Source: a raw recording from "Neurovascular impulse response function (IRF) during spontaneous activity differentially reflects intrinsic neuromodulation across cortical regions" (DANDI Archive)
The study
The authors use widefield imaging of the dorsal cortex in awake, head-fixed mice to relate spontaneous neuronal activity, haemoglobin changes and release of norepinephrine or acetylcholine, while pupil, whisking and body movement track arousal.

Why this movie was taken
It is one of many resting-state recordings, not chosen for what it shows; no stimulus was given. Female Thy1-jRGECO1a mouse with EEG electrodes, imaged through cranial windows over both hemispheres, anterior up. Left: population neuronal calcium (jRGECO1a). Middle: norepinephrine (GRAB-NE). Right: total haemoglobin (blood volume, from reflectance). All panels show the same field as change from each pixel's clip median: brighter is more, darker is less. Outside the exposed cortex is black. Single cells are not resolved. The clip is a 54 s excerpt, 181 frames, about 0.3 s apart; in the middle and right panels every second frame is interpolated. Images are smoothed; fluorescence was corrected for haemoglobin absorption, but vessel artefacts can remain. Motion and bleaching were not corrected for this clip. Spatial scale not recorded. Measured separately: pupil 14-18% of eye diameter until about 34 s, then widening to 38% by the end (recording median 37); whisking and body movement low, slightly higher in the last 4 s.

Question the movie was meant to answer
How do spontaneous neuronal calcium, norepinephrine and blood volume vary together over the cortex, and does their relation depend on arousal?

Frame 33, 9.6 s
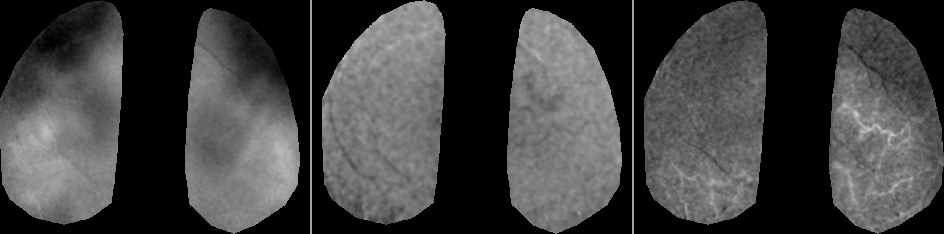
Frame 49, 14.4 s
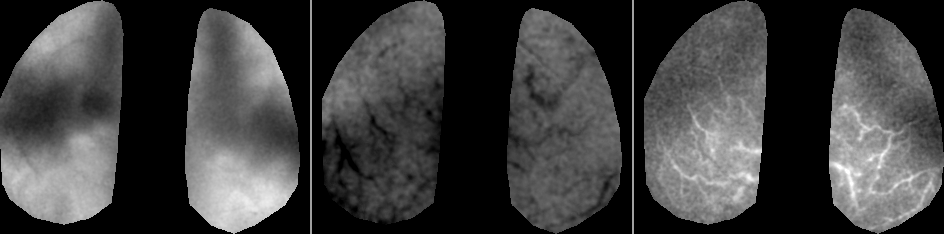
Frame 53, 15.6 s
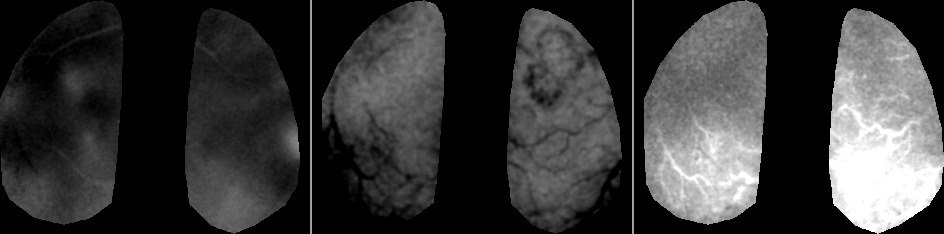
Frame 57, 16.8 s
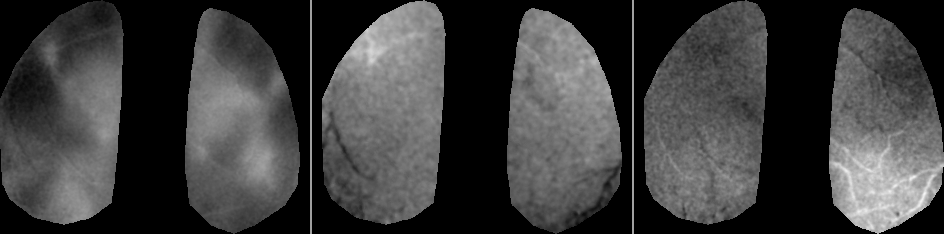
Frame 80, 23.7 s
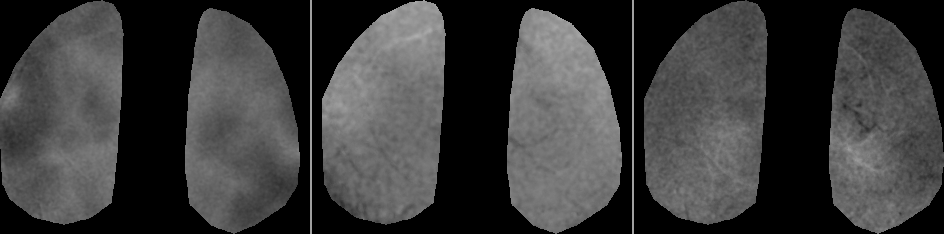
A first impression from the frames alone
Blood response first amplifies, then nearly fails, although norepinephrine remains below its median. Seen and in the notes: bursts at 13.2-15.0 s lead to filling of vessels and intervening tissue at 15.3-15.6 s, up to the display limit. A similarly strong posterior burst at 18.9 s leaves no visible arterial filling at 19.8 s and adds only about 0.3 uM. Norepinephrine is about 1-2% below median then, so adrenergic block does not readily explain the failure. Inference: closely spaced bursts may sum more than linearly and then leave vessels refractory for several seconds, or the first bursts recruited dilating interneurons that the later one did not.

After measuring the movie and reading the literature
Two posterior calcium events, very different blood responses
In one mouse, a two-second train of posterior brain activity was followed by a large rise in blood volume while a later single-frame burst was followed by almost none; the burst carried far less total activity, but with calcium sampled only every 0.3 s this one pair cannot show whether vessels became unresponsive.

The decisive test cannot be run here: it needs the unsampled 10 Hz calcium and repeated trains. What follows rests on one train and one later burst in one mouse; none of four other calcium movies held a comparable dilation.

Active neurons normally dilate nearby arterioles about a second later. Right posterior blood volume rose from 0.78 to at least 3.97 uM after a train at 13.2-15.0 s, with 61% of pixels at the display limit; the left, barely clipped, reached 2.75 uM. After the 18.9 s burst it rose 0.35 and 0.22 uM. This contrast is seen.

The neuronal events were not equal as sampled. The train had four strong frames; the burst had one, then a trough, with 3.5-4.5 times less positive calcium. Blood per unit calcium in the train matched an earlier train at 7.5 s, so amplification is not shown. Yet squaring calcium, fitted outside 12.5-24 s, predicts the peak better than a linear model, while greatly over-predicting the 18.9 s response. That is the pattern the first reader proposed, and I cannot dismiss it.

Refractoriness has evidence both ways. Against it, all peak-matched dilated blocks (25 of 25 right, 12 of 12 left) responded more at 20.4-21.6 s, and 14 left blocks without strong prior dilation were equally weak at 18.9 s. For it, the linear model over-predicts the right response (1.05 against 0.35 uM), and when net calcium was matched 17 of 21 right blocks still responded more later. Recovery between 18.9 and 20.4 s would fit that too.

My own first account, that brief bursts usually give little, did not survive counting: 6 of 10 one-frame events gave 0.35 uM or less, but so did 29 of 60 longer ones, and calcium explains little of the pooled variation. Less summed activity remains the likeliest cause of the weak response, at about 60%, with the left fitting well and the right not.

Excerpting could have produced part of this. Dropping alternate calcium frames erases either the train or the burst, and two thirds of the recorded frames are already absent. Norepinephrine cannot be separated from haemoglobin absorption: the sensor mirrors blood volume at zero lag. A broad low-arousal component is inferred from under-prediction in middle cortex; similar components are published.

Imperfect conversion of spontaneous calcium into blood signals is known (PMC6284571), as is duration dependence. The source paper was not found; its abstract treats arousal, not burst history. Nothing new is established.

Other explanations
1. Vessels refractory or attenuated for several seconds (~15%). For: right over-prediction (1.05 vs 0.35); net-matched right blocks 17 of 21; nominal r -0.24 between residual and prior maximum over 85 events (also expected from regression to the mean). Against: 25 of 25 and 12 of 12 peak-matched blocks dilated more 1.5 s later (recovery by then is possible, so this is not decisive); undilated left blocks equally weak; pooled clusters rho -0.14, p 0.17.
2. Supralinear summation (~20%). For: held-out squared calcium predicts 2.90 left (observed 2.74) and 5.22 right (observed at least 3.96). Against: it predicts 2.59 / 0.91 uM for 18.6-19.8 s, observed 0.35 / 0.22; gain per unit calcium equals the 7.5 s train; pooled gain falls with size (rho -0.49, partly built in).
3. Low-NE or low-arousal dilation adding to the peak (~45% as contributor). For: GRAB-NE raises R2 to 0.87-0.89 with raw calcium. Against: zero-lag mirror of HbT (r -0.88 / -0.91) and dark vessels suggest absorption; mutant-sensor control coupling is weak but from another mouse.
4. Excerpting artefact (~25% as contributor). Using every second calcium frame removes either the train or the burst (right positive integral 11.6 vs 0.0, or 0.0 vs 4.3), so two thirds of the 10 Hz calcium missing could change both integrals.
5. Different interneurons (~5-10%): untestable.

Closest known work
Nearest: PMC6284571 (passages read): mouse calcium and haemodynamic imaging; conversion of calcium patterns to haemodynamic patterns is imperfect, worse with strong vascular signal or weak neuronal activity. Same: event-to-event variation in spontaneous coupling. Differs: spatial pattern fidelity, no burst intervals.
Record of dandiset 001543 (read): same data, coupling fails at high NE; here pupil and NE are low.
PMC13057424 (passages read): monkey BOLD grows with stimulus duration, nonlinear at short and saturating at long. Differs: BOLD, vibrotactile stimulation.
PMC12604857 (passages read): mouse nNOS-cell ablation reduces responses to sustained, not brief, stimulation and removes the undershoot. Differs: evoked, ablation.
PMC4922613 (passages read): local and larger pupil-linked global haemodynamic components in awake mice. Differs: visual stimulation, no calcium.
PMC7758068 (passages read): much larger HbT oscillations in NREM sleep than at rest. Differs: sleep scored; here only a small pupil.
Left as new: nothing established; a possible right-sided attenuation in one event.

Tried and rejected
Ridge impulse responses: unstable late lags; replaced by gamma models. Linear, rectified and squared calcium with undershoot, drift or GRAB: no calcium-only model captures both the peak and the weak response well on both sides. My first claim that brief bursts usually give little was tested and withdrawn (6 of 10 vs 29 of 60). The ROI chosen for its second rise (0.91 to 2.89 uM) is circular and was replaced by blocks chosen from the first dilation. Blocks and ROIs in one movie are not independent. Not run: 10 Hz calcium and paired optogenetic bursts (unavailable); motion was not measured, and paired bright and dark vessel edges near 19.8 s suggest small shifts.

